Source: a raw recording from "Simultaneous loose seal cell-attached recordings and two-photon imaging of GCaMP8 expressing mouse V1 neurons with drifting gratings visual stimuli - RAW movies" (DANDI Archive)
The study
The authors test jGCaMP8 calcium sensors, delivered by AAV (synapsin promoter), in layer 2/3 of mouse primary visual cortex. In lightly anaesthetized mice they image cell bodies and neuropil while a loose-seal pipette records one neuron's action potentials, to ask how quickly and reliably fluorescence reports spikes.

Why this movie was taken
It is one of many such paired recordings, not chosen for what it shows. The sensor is jGCaMP8f, brighter when calcium rises; depth about 108 µm. Top panel: fluorescence. Bottom panel: dF/F of the same field against each pixel's 25th percentile in the clip, black -11.8% to white +128.2%. The pipette-recorded putative pyramidal neuron is about 42% from the left and 64% from the top of each panel; its spike trace is not shown. Full-field gratings (1 Hz) drift at 1.8-3.8 s (90 deg), 5.8-7.8 (225), 9.8-11.8 (45), 13.8-15.8 (315), 17.8-19.8 (90), 21.8-23.8 (45), 25.8-27.8 (45) and 29.8-31.8 (225). Acquired at 122 Hz, 20 raw frames averaged per frame (about 0.16 s), 201 frames, 0-32.8 s; 0.42 µm per pixel. No motion or bleaching correction; light smoothing.

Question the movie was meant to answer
Does fluorescence change in the recorded neuron, other cell bodies or neuropil, when, and with what relation to the gratings?

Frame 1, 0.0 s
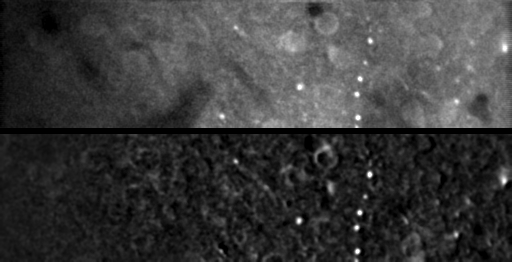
The tissue is layer 2/3 of visual cortex, where pyramidal cell and interneuron bodies sit in neuropil, a dense mesh of axons, dendrites and synapses. Synapsin-driven jGCaMP8f fills neurons. When a neuron spikes, voltage-gated channels admit calcium, which binds the sensor and brightens it until buffers and pumps clear it. Because this sensor is fast, brief bursts should give brief flashes, though averaging over 0.16 s blunts them. The gratings will test which neurons and processes are driven, and by which directions.

Before the first grating, most of the tissue is near baseline. Several somata are faint, some rimmed because the sensor is largely excluded from the nucleus, and unlabelled dark gaps and bands are probably blood vessels. The recorded neuron does not stand out in dF/F, so there is no sign of strong firing. A row of bright, spaced beads exceeds its own baseline. It is probably a varicose axon, although a beaded dendrite is possible. Because each baseline is drawn from the whole clip, the beads may hold raised calcium or may simply be in better focus now than at other times. One ring-shaped soma and a few isolated puncta are also raised. Bright edges beside dark ones suggest slight tissue displacement, so these rises need their time course to confirm calcium entry.

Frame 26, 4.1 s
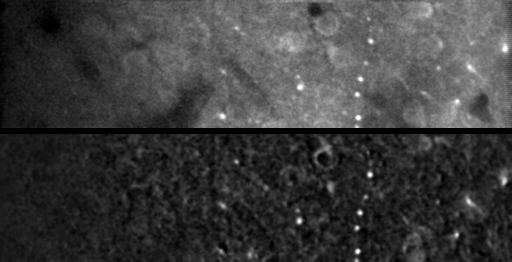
A short neurite on the far side of the field, near the dark vessel-like gap, takes in calcium just after the first grating (90 deg) ends. It is near its resting level until 3.9 s, then brightens along a tapering length at 4.1 s, about 0.3 s after offset. Its elongated shape suggests a stretch of dendrite or axon, driven by local synaptic input or spikes. An upper-edge soma is rising at the same time, as are separate puncta, including one beside the recorded neuron. These could be late or offset responses, or spontaneous activity; one presentation cannot separate them.

During the grating itself, a small structure beside the persistent ring-shaped soma flashes at 2.3 s, half a second after onset. The neuropil then climbs slowly, by about 8% between 2.1 and 3.4 s, as weak input to many axons and dendrites would produce. Near the end, at 3.4 s, the recorded soma brightens for one time point by about 13%, roughly twice its surroundings. The pipette caught two spikes then, so this small flash is probably its calcium signal.

The beaded process stays bright before, during and after the grating. With so fast a sensor, strong resting fluorescence is likelier than sustained calcium. The persistent ring-shaped soma edge fits that too.

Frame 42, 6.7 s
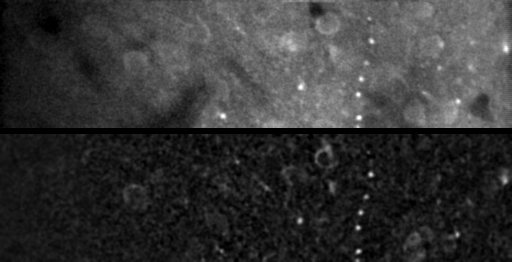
A neuron to one side of the recorded cell, across the large dark vessel-like band, takes in a burst of calcium as the second grating (225 deg) begins. Its soma is at baseline at 5.7 s, bright at 5.9 s and largely back by 6.2 s, with a dimmer centre where the nucleus largely excludes the sensor. Such a fast fall fits a short spike burst followed by rapid calcium clearance and sensor unbinding. A fainter ring returns at 6.7 s, roughly one cycle later, possibly phase-locked drive. However, the first flash comes so soon after onset that chance spontaneous firing remains possible.

The recorded neuron also fires early in this grating. Its soma rises by about 18% at 6.2 s, some 0.4 s after onset, stays near 10% to 6.6 s and then fades, matching four spikes that the pipette recorded at 6.2-6.5 s. The glow is diffuse, because a few spread-out spikes load the cell only weakly.

Activity also occurs with no grating on. An upper-edge soma peaks at 4.3 s, one of a pair at the lower edge at 4.4 s, and a soma beside the far round dark gap brightens weakly at 4.6 s. The neurite that lit at 4.1 s loses most of its signal in the same period, supporting a real transient. The neuropil is up about 6% at 6.2 s and then falls.

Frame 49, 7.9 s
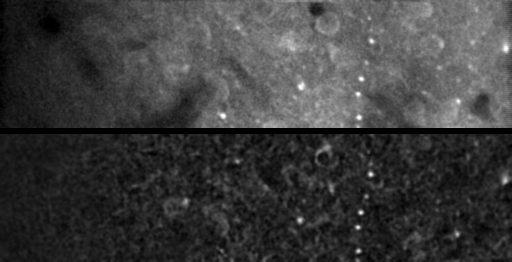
The recorded neuron now takes in its largest calcium load so far, late in the second grating (225 deg). Its soma is near background at 7.4 s, up by about 29% at 7.5 s, down to 12% at 7.7 s, and up again to about 19% at 7.9 s. The pipette recorded five spikes from 7.5 to 7.9 s, so the second rise is probably renewed firing, not merely slow clearance. Signal fills the soma more evenly than a ring, perhaps because the focal plane grazes cytoplasm above or below the nucleus. This is its second response to the same presentation, about 1.3 s after the first, so it does not keep strictly to the one-second cycle.

The neuron across the vessel-like band keeps its ring until 6.9 s, then returns to baseline and stays there at 7.7 s, which weakens my suggestion of phase-locked drive. Another soma, between it and the recorded cell, brightens with a hot spot on its rim at 7.9 s, just after offset. These neurons light at different moments, and the neuropil rises only by a few percent, so shared grating drive remains unproven.

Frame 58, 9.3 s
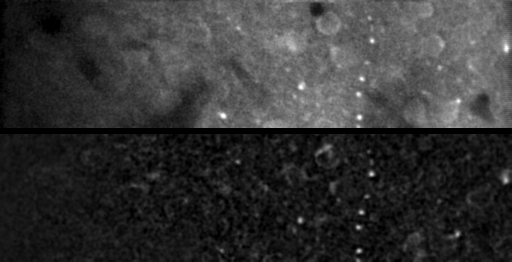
Between gratings, single neurons keep taking in calcium at scattered moments, which points to spontaneous firing under light anaesthesia. The recorded neuron clears slowly: its glow is still near 10% at 8.2-8.4 s, is topped up slightly at 8.7 s, when the pipette recorded a single spike at 8.6 s, and is gone by about 9.2 s. That top-up is barely above noise, so one spike is close to the limit of what this recording shows. The hot-spotted soma's signal has cleared by 8.2 s.

Other cells then take their turn. Two neighbouring somata at the field's lower edge, near the far dark gap, are raised at 8.2-8.4 s; one stays weakly raised through 9.3 s. A compact process at the upper edge flashes at 8.5 s, and a soma near it fills at 8.9 s before fading by 9.2 s. Their proximity does not show that they belong to one cell. At 8.7 s a ring-shaped soma in the dim far region brightens, and so does the neurite by the far dark gap that lit after the first grating. A soma cut by the far edge is also raised at 8.7-8.9 s. By 9.3 s only faint rings remain.

With no grating on for about a second, such events make chance timing a stronger explanation for the earlier single responses, although delayed offset effects remain possible. The neuropil holds a weak plateau, then falls at 9.2 s.

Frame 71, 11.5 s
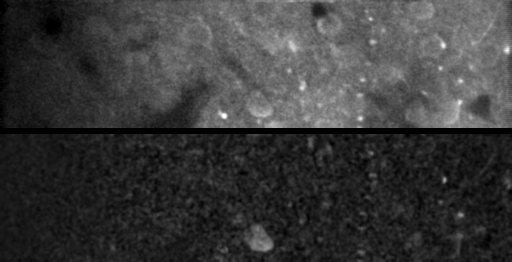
Two neurons take in calcium during the third grating (45 deg), again at different moments. The upper-edge soma that fired at 8.9 s lights again at 10.5 s, about 0.7 s after onset, and is nearly back to baseline by 10.8 s, as a short burst would produce. A large soma close to the recorded neuron is at baseline at 11.2 s, flashes at 11.3 s, about 1.5 s after onset, and is still strongly bright throughout its visible profile at 11.5 s. That strength suggests several spikes, but whether it is driven by this direction needs the repeats. The recorded neuron shows no clear rise, and the pipette recorded no spikes; the neuropil changes by only a few percent.

The tissue is also drifting in depth: the beaded process and the persistent ring-shaped soma, dimming gradually since the second grating, are now faint while other puncta and a thin, curved neurite emerge. This supports stable resting brightness moving through focus, rather than calcium changing in the beads. The same drift may exaggerate the large soma's flash, though its sudden, filled rise still favours calcium entry.

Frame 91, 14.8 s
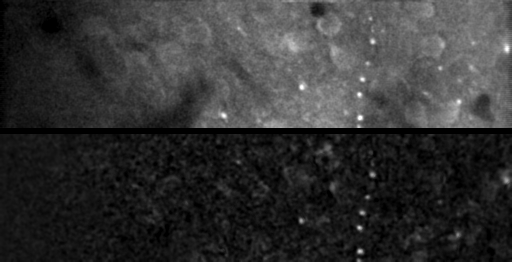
The recorded neuron takes in its largest calcium load of the clip so far with no grating on. Its soma is at background at 12.6 s, jumps by about 35% at 12.8 s, is still up 28% at 13.0 s and is nearly clear by 13.6 s. The pipette recorded four spikes at 12.8 s, a full second after the 45 deg grating ended, so a tight spontaneous burst gives a larger flash than the spread-out spikes during 225 deg. This weakens the case that 225 deg drove its earlier firing.

Other neurons join it. The upper-edge soma is raised from 12.5 s, peaks near 13.0 s and peaks again at 13.8 s, and a soma between the two brightens at 13.0 s. The neurite by the far dark gap lights at 12.1-12.3 s, as it did after the two earlier gratings, and again at 13.0 s. This shared moment could be a brief spontaneous network event or a delayed offset effect. The surrounding neuropil hardly changes.

The large soma beside the recorded neuron clears most of its calcium within half a second: only a faint trace remains at 12.0 s. That rapid fall supports a real calcium transient over a focus artefact.

During the fourth grating (315 deg), a ring-shaped soma in the dim far region brightens faintly at 14.3 s, and a far-side soma begins a weak rise at 14.6 s; the recorded neuron does not respond. The beads sharpen together at 14.8 s, as expected if the tissue drifts back in depth.

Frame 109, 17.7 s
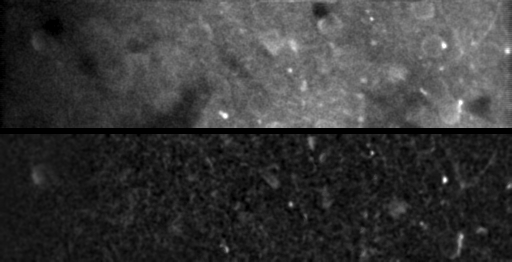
Several neurons take in calcium within a second of each other late in the fourth grating (315 deg). A far-side soma, weakly raised since 14.6 s, fills at 15.1 s, about 1.3 s after onset, and stays full to 15.4 s, so it probably fires several spikes; it is almost clear by 16.2 s. An upper-edge neuron fills at 15.3 s and is nearly back by 15.7 s. The large neighbour of the recorded cell rises about half as much at 15.4 s as in the 45 deg grating, and a soma near the centre lights at 15.9 s, at offset. Shared visual drive is possible, but this direction is not repeated here, so a coincidence or a spontaneous network event cannot be excluded.

With the grating off, the neuron across the vessel-like band, which fired at the onset of 225 deg, lights again at 17.1 s, reaching about half its earlier rise. A ring-shaped soma beside the far round dark gap brightens at 17.7 s. Both are more probably spontaneous, which weakens visual drive as the cause of that earlier onset flash. The recorded neuron and broad neuropil show no clear rise.

The tissue then shifts in depth almost at once, at about 17.1-17.2 s: the beads vanish while a bright punctum, a curved neurite and the faint outline of a filled soma come into focus together.

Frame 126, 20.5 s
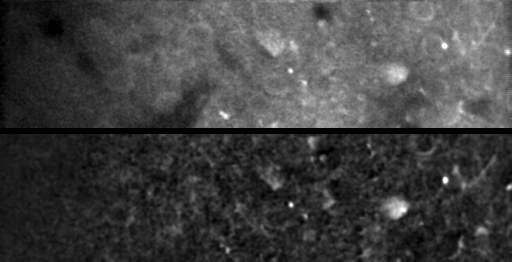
The far-side neuron beside the curved neurite, which fired strongly during 315 deg, takes in calcium again in the second 90 deg grating. It brightens as a ring at 18.2 s, about 0.4 s after onset, fades by 18.7 s, and returns just as weakly at 19.2 s, one grating cycle later. Two flashes a cycle apart would suit phase-locked drive, but two cycles are too few to establish it. I noted no matching flash at the first 90 deg presentation, so direction-driven firing is unproven. The soma beside the round dark gap also flashes a second time at 18.2 s and has faded by 18.7 s.

The most prominent neuron, a filled soma in the far half, behaves differently: it climbs slowly from 17.2 s, jumps between 19.4 and 19.5 s and stays bright to 20.5 s, past grating offset. Sustained firing could do this, but the curved neurite, an upper ring and neighbouring puncta strengthen over the same period, so continuing depth drift probably contributes, perhaps dominantly.

The neuropil rises by about 7% during the grating, as it did in the first 90 deg presentation. It rises by a similar amount at 20.5 s with no grating on, however, so field-wide spontaneous input could explain both. The recorded soma does not rise above its surroundings, even when the pipette recorded a single spike at 18.5 s.

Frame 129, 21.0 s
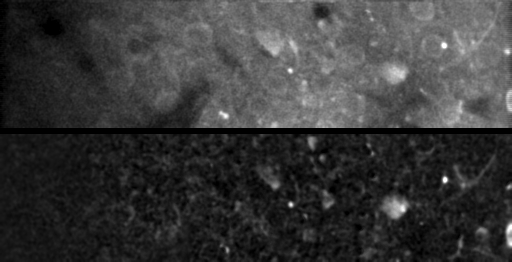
A neuron cut by the far edge of the field takes in a large amount of calcium between gratings. Its soma is at baseline at 20.7 s, shows a faint rim at 20.8 s and is intensely bright at 21.0 s, with a dark centre where the nucleus largely excludes the sensor. Neighbouring puncta and neurites hold their positions, so tissue sliding into view is an unlikely cause, and a burst of several spikes is more probable. The rise begins about 1 s after the 90 deg grating ended and before the next starts, which favours spontaneous firing over visual drive, though this is a single event. It follows the weak neuropil rise at 20.5-20.7 s, which has faded by 21.0 s; a shared spontaneous input is possible but not shown.

The filled soma stays almost unchanged for over a second after offset, while other neurons here clear within half a second. The curved neurite persists too. This strengthens the case for resting fluorescence held in focus by drift, although sustained firing is not excluded. The recorded neuron shows no clear rise.

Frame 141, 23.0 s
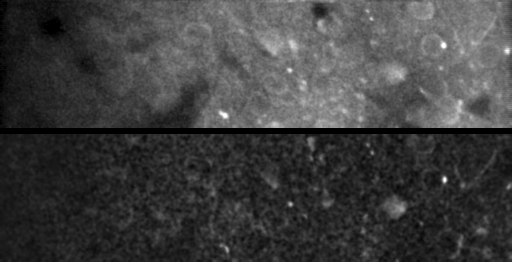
The upper-edge neuron takes in calcium early in the second 45 deg grating. Only a faint arc before onset, its perinuclear cytoplasm brightens from 22.3 s, peaks at 22.5 s, about 0.7 s after onset, and has mostly faded by 23.0 s. A short burst or several spikes would produce this. It lies where the upper-edge soma fired about 0.7 s into the first 45 deg grating, now cut through its nucleus after the depth drift, so it is probably the same cell. That is the best hint yet of a repeatable response, but this cell also fired at 4.3, 8.9 and 12.5-13.9 s with no grating on.

The recorded neuron responds weakly as well. Its soma rises by about 15-17% at 22.6-22.8 s, roughly twice its surroundings, and the pipette recorded three spikes at 22.5-22.7 s. A single spike at 21.4 s left no clear mark. It fired no spikes in the first 45 deg grating, so this is no sign of tuning. The neuropil brightens across the field at the same time, reaching about 9% by 23.0 s.

The edge neuron's large burst is nearly cleared by 21.3 s, supporting a true calcium transient. The filled soma instead drops within one time point at 21.5 s as the curved neurite dims too, further supporting a shift in depth over sustained firing.

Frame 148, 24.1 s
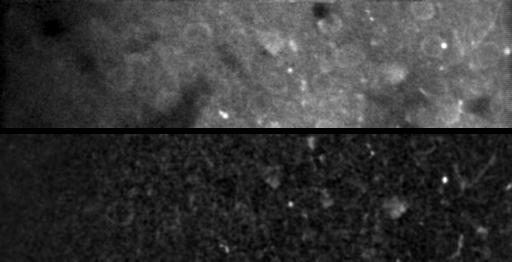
The neuropil holds a weak field-wide calcium rise through the last part of the second 45 deg grating and loses it at offset. It peaks near 10% at 23.4 s, then falls to about 4% by 23.8 s and 1-2% by 24.1 s. Many axons and dendrites with weak shared input would do this, and the timing suits a grating-related drive, although a spontaneous fluctuation of similar size occurred at 20.5 s with no grating on. In other work in this layer, neuropil is driven by gratings and is also coherent over at least 200 µm without reference to the stimulus, more so under light anaesthesia (PMC5519560).

No soma shows a clear new flash. The recorded neuron's signal follows the mesh around it, so neuropil calcium probably accounts for its glow at 23.0-23.5 s. A faint ring in the dim far region at 24.1 s is too weak to call firing.

The tissue itself is moving. The filled soma shrinks at 23.8 s, recovers at 23.9 s and shrinks again at 24.1 s. Reversible displacement, probably from breathing, explains this better than spiking, so weak rim changes deserve caution.

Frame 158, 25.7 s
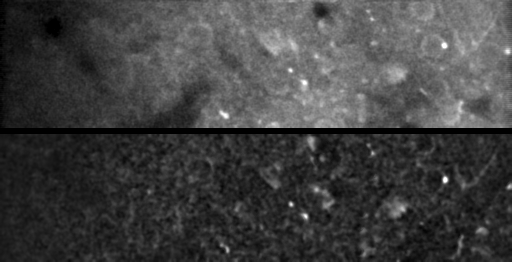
Calcium rises locally in small processes while most cell bodies stay quiet between gratings. A punctum beside the persistently bright spot in the far half brightens modestly at 24.9 s, weakens by 25.3-25.4 s and becomes intense at 25.7 s. A second spot, at the end of a nearby weak, curved process, brightens at that last moment too. The adjacent bright spot and the filled soma change much less, so displacement alone is unlikely. The puncta are probably boutons, spines or short dendritic stretches taking in calcium through spikes or synaptic input. Shared timing could mean one parent neurite or common input, but no connection is visible. Because the strong rise comes just before the next grating (45 deg), spontaneous activity is likelier than visual drive.

The neuropil as a whole also rises at these two moments, by about 7% at 25.1 s and 9% at 25.7 s, so the puncta may stand out within a wider spontaneous wave of input. The recorded neuron follows its surroundings and shows no flash of its own; the single spike recorded at 24.4 s is not clearly visible.

The filled soma flattens at 25.4 s as a thin process appears against its edge, then regains its shape, fitting brief tissue movement.

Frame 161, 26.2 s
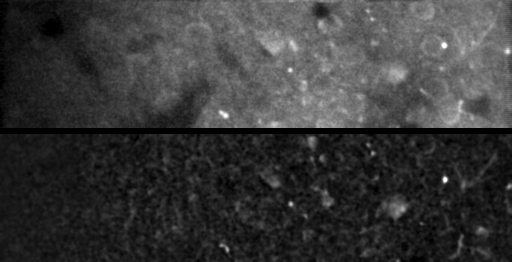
The punctum that lit just before the third 45 deg grating quickly loses its calcium. It is intense at 25.7 s, much weaker by 25.9 s, and only a faint sliver by 26.2 s. The spot at the end of the nearby curved process dims over the same time, while the steady bright punctum beside the first one barely changes. That contrast supports a local calcium transient over tissue movement. A small process has much membrane for its volume, so pumps can clear calcium quickly, and this fast sensor follows. The parallel fall keeps one parent neurite or common input possible, but does not prove either.

The weak neuropil rise of 25.7 s also ebbs through the grating's first 0.4 s, so the grating's onset brings no prompt field-wide drive. No soma clearly fires. The upper-edge ring's rise in the previous 45 deg presentation peaked about 0.7 s after onset, so it is too early to judge repeatability. The recorded neuron stays near its surroundings. The filled soma broadens slightly and a neurite branch sharpens by 26.2 s, most likely through continuing tissue displacement.

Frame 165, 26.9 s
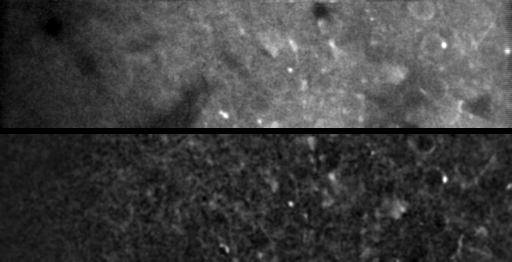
Calcium now rises across the neuropil more abruptly than at any earlier moment, about 1.1 s into the third 45 deg grating. The mesh between cell bodies is at its low point at 26.6-26.7 s, then brightens by nearly 10% within one time point at 26.9 s. Several cell bodies stay darker than the mesh around them, which fits calcium entering axons and dendrites better than a change in illumination. Weak shared input, driven by the grating or by a spontaneous network event, could do this; the comparable rises at 20.5 and 25.7 s, with no grating on, keep the second possibility open.

A short process in the far half and a punctum at the lower edge also brighten abruptly at 26.9 s, as does a soma beside that process. These are probably local calcium entry on top of the wider rise. The upper-edge ring shows no rise beyond its surroundings at 0.5-1.1 s after onset, so its early 45 deg response is not repeated a third time.

A side branch appears beside the far dark gap at the same moment, so some tissue movement accompanies the change. The recorded neuron fires no spikes and shows no distinct somatic flash.

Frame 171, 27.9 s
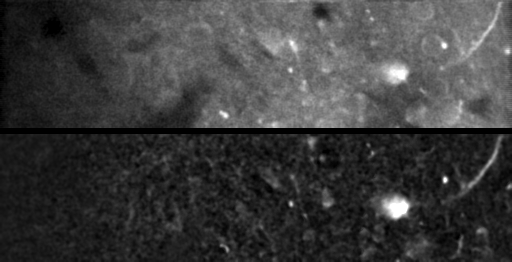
The filled soma in the far half and the curved neurite near the far edge load strongly together late in the third 45 deg grating. Both climb from about 27.1 s and steepen after 27.4 s; the neurite peaks at 27.7 s and the soma at 27.9 s, just past offset. The adjacent steady punctum and the neurite beside the far dark gap change much less, so tissue movement alone is a poor explanation. Repeated spiking, with calcium entering faster than it is cleared, would give this build-up over several frames. The neurite tapers toward the soma, and a very faint process seems to bridge the gap, so it is probably that neuron's dendrite, though the link is close to background. A third cell, at the lower edge below the filled soma, brightens diffusely over the same interval, peaking at 27.7 s, so common input to neighbours is likely as well. The rise began over a second into the grating and did not clearly follow earlier 45 deg onsets, so tuning remains unproven.

The short process and lower-edge punctum peak at 27.1 s and largely clear by 27.4 s, as brief local transients would. The soma beside the process peaks with it. The neuropil reaches about 12%, its highest level, at 27.1-27.2 s, then decays to about 5% by 27.9 s, just as the filled soma peaks. The recorded neuron shows no clear flash.

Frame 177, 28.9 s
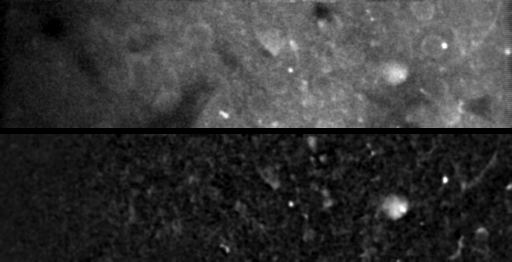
The filled soma and the curved neurite now lose calcium together once the 45 deg grating is off, as expected if spiking has stopped or slowed and clearance has overtaken entry. The neurite weakens strongly by 28.2 s and is a faint line by 28.5 s. The soma is still intense at 28.0 s, falls through 28.5 s, then levels off still well above its baseline. The neighbouring steady punctum hardly changes, which supports a calcium load over a focus shift. A thin process has more membrane for its volume, so faster clearance there is plausible and does not rule out a single parent cell. The soma's remaining glow could be leftover calcium, continued weak firing or resting fluorescence brought into focus by drift.

As the neurite fades, a faint second arm meeting it in a V becomes easier to see, possibly a branch or merely a crossing process. The recorded neuron and the neuropil show no clear rise.

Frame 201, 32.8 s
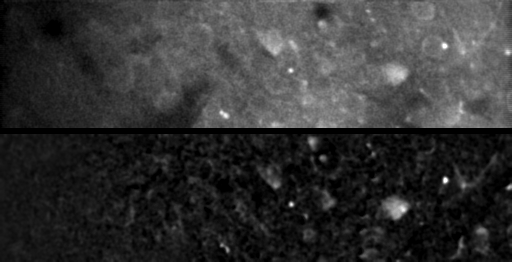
No neuron shows a clear new calcium burst during the second 225 deg grating. The recorded soma stays at background throughout, and the pipette recorded no spikes during the grating, whereas it fired nine around the first 225 deg presentation. The neuron across the vessel-like band shows no return either. So neither cell is reliably driven by this direction, at least in its present state. A single spike of the recorded neuron at 32.0 s, just after offset, leaves no clear calcium signal. The neuropil rises by only about 4% at 30.2 s.

The filled soma, after a slight further fall by 29.5 s, holds a raised level, with small fluctuations, to 32.8 s. Leftover calcium should have cleared by then, so resting fluorescence held in focus by drift is likeliest, with steady weak firing still possible. Both arms of the V also persist, flickering slightly with the soma and upper ring, as tissue movement would cause.

Overall, calcium rose in scattered single cells and processes. The recorded neuron's bursts of two or more spikes were visible, its single spikes mostly were not, and it showed no repeatable grating response. The neuropil rose weakly several times, both during and between gratings.

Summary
Spiking or synaptic input lets calcium into neurons, where it binds jGCaMP8f and brightens it. Pumps and buffers then clear the calcium, and most somatic flashes here faded within about half a second. Activity was sparse, with different cells firing at scattered moments. The recorded neuron flashed whenever it fired several spikes: about 18% at 6.2 s and 29% at 7.5 s during a grating, 35% at 12.8 s with no grating on, and more weakly at 3.4 and 22.6-22.8 s. Its single spikes were mostly invisible. An upper-edge soma fired repeatedly, a large neighbour flashed at 11.3 s, several cells lit within a second at 15.1-15.9 s, and an edge neuron fired strongly at 21.0 s between gratings. Small processes had their own transients, notably at 4.1 and 25.7 s. The filled soma and curved neurite loaded together at 27.1-27.9 s, then partly cleared. The neuropil rose weakly several times, most at 27.1-27.2 s (about 12%). The tissue drifted in depth from about 7 s, with an abrupt shift near 17.1 s, so many lasting changes in dF/F reflect resting brightness moving through focus.

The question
Fluorescence does change in the recorded neuron, in other somata (among them 4.3, 5.9, 8.7-8.9, 10.5, 11.3, 13.0, 15.1-15.9, 17.1, 21.0 and 22.5 s), in small processes and in neuropil. In the recorded neuron the flashes match the pipette: bursts of three to five spikes stand out, a pair is marginal, and single spikes are close to noise. A relation to the gratings is not established. It fired nine spikes around the first 225 deg presentation and none in the second, three in one of three 45 deg presentations, and its brightest burst came a second after a grating ended. The upper-edge soma fired about 0.7 s into two of three 45 deg presentations, but also several times with no grating on. The neuropil rose by about 5% on average in both 90 deg presentations and by about 10% in later 45 deg ones, but also rose by 7-9% between gratings. In other work, layer 2/3 neuropil is both grating-driven and spontaneously coherent over at least 200 µm, more so under light anaesthesia (PMC5519560). Few repeats, depth drift and averaging could hide weak tuning.

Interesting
1. The filled soma and curved neurite loaded together at 27.1-27.9 s, and the neurite, which tapers toward that soma, cleared first. They are probably one neuron, whose thin process exports calcium faster, but could be two cells sharing input; a third cell below them rose at the same time, just after the largest neuropil rise. I am confident of the joint calcium rise and moderately confident of the connection. A stack tracing the process, or dye-filling the soma, would test it.

2. At 12.8-13.0 s, a second after a grating ended, the recorded neuron, an upper-edge soma and a soma between them lit together, and a neurite by the far dark gap had lit just before and did so again. That neurite also brightened after the two earlier gratings (0.3 and 0.9 s after offset). This may be a spontaneous network event or an offset response; I have low confidence in either. Many repeats with varied grating durations would separate them.

3. The filled soma lacks the dark nucleus seen in ring-shaped cells. The focal plane may miss its nucleus, or sensor may have entered it; in other work with GCaMP6m, nucleus-filled neurons were less responsive (PMC9699699), yet this cell gave one of the strongest rises here. I have low confidence in nuclear filling. A depth stack with a nuclear marker would decide.

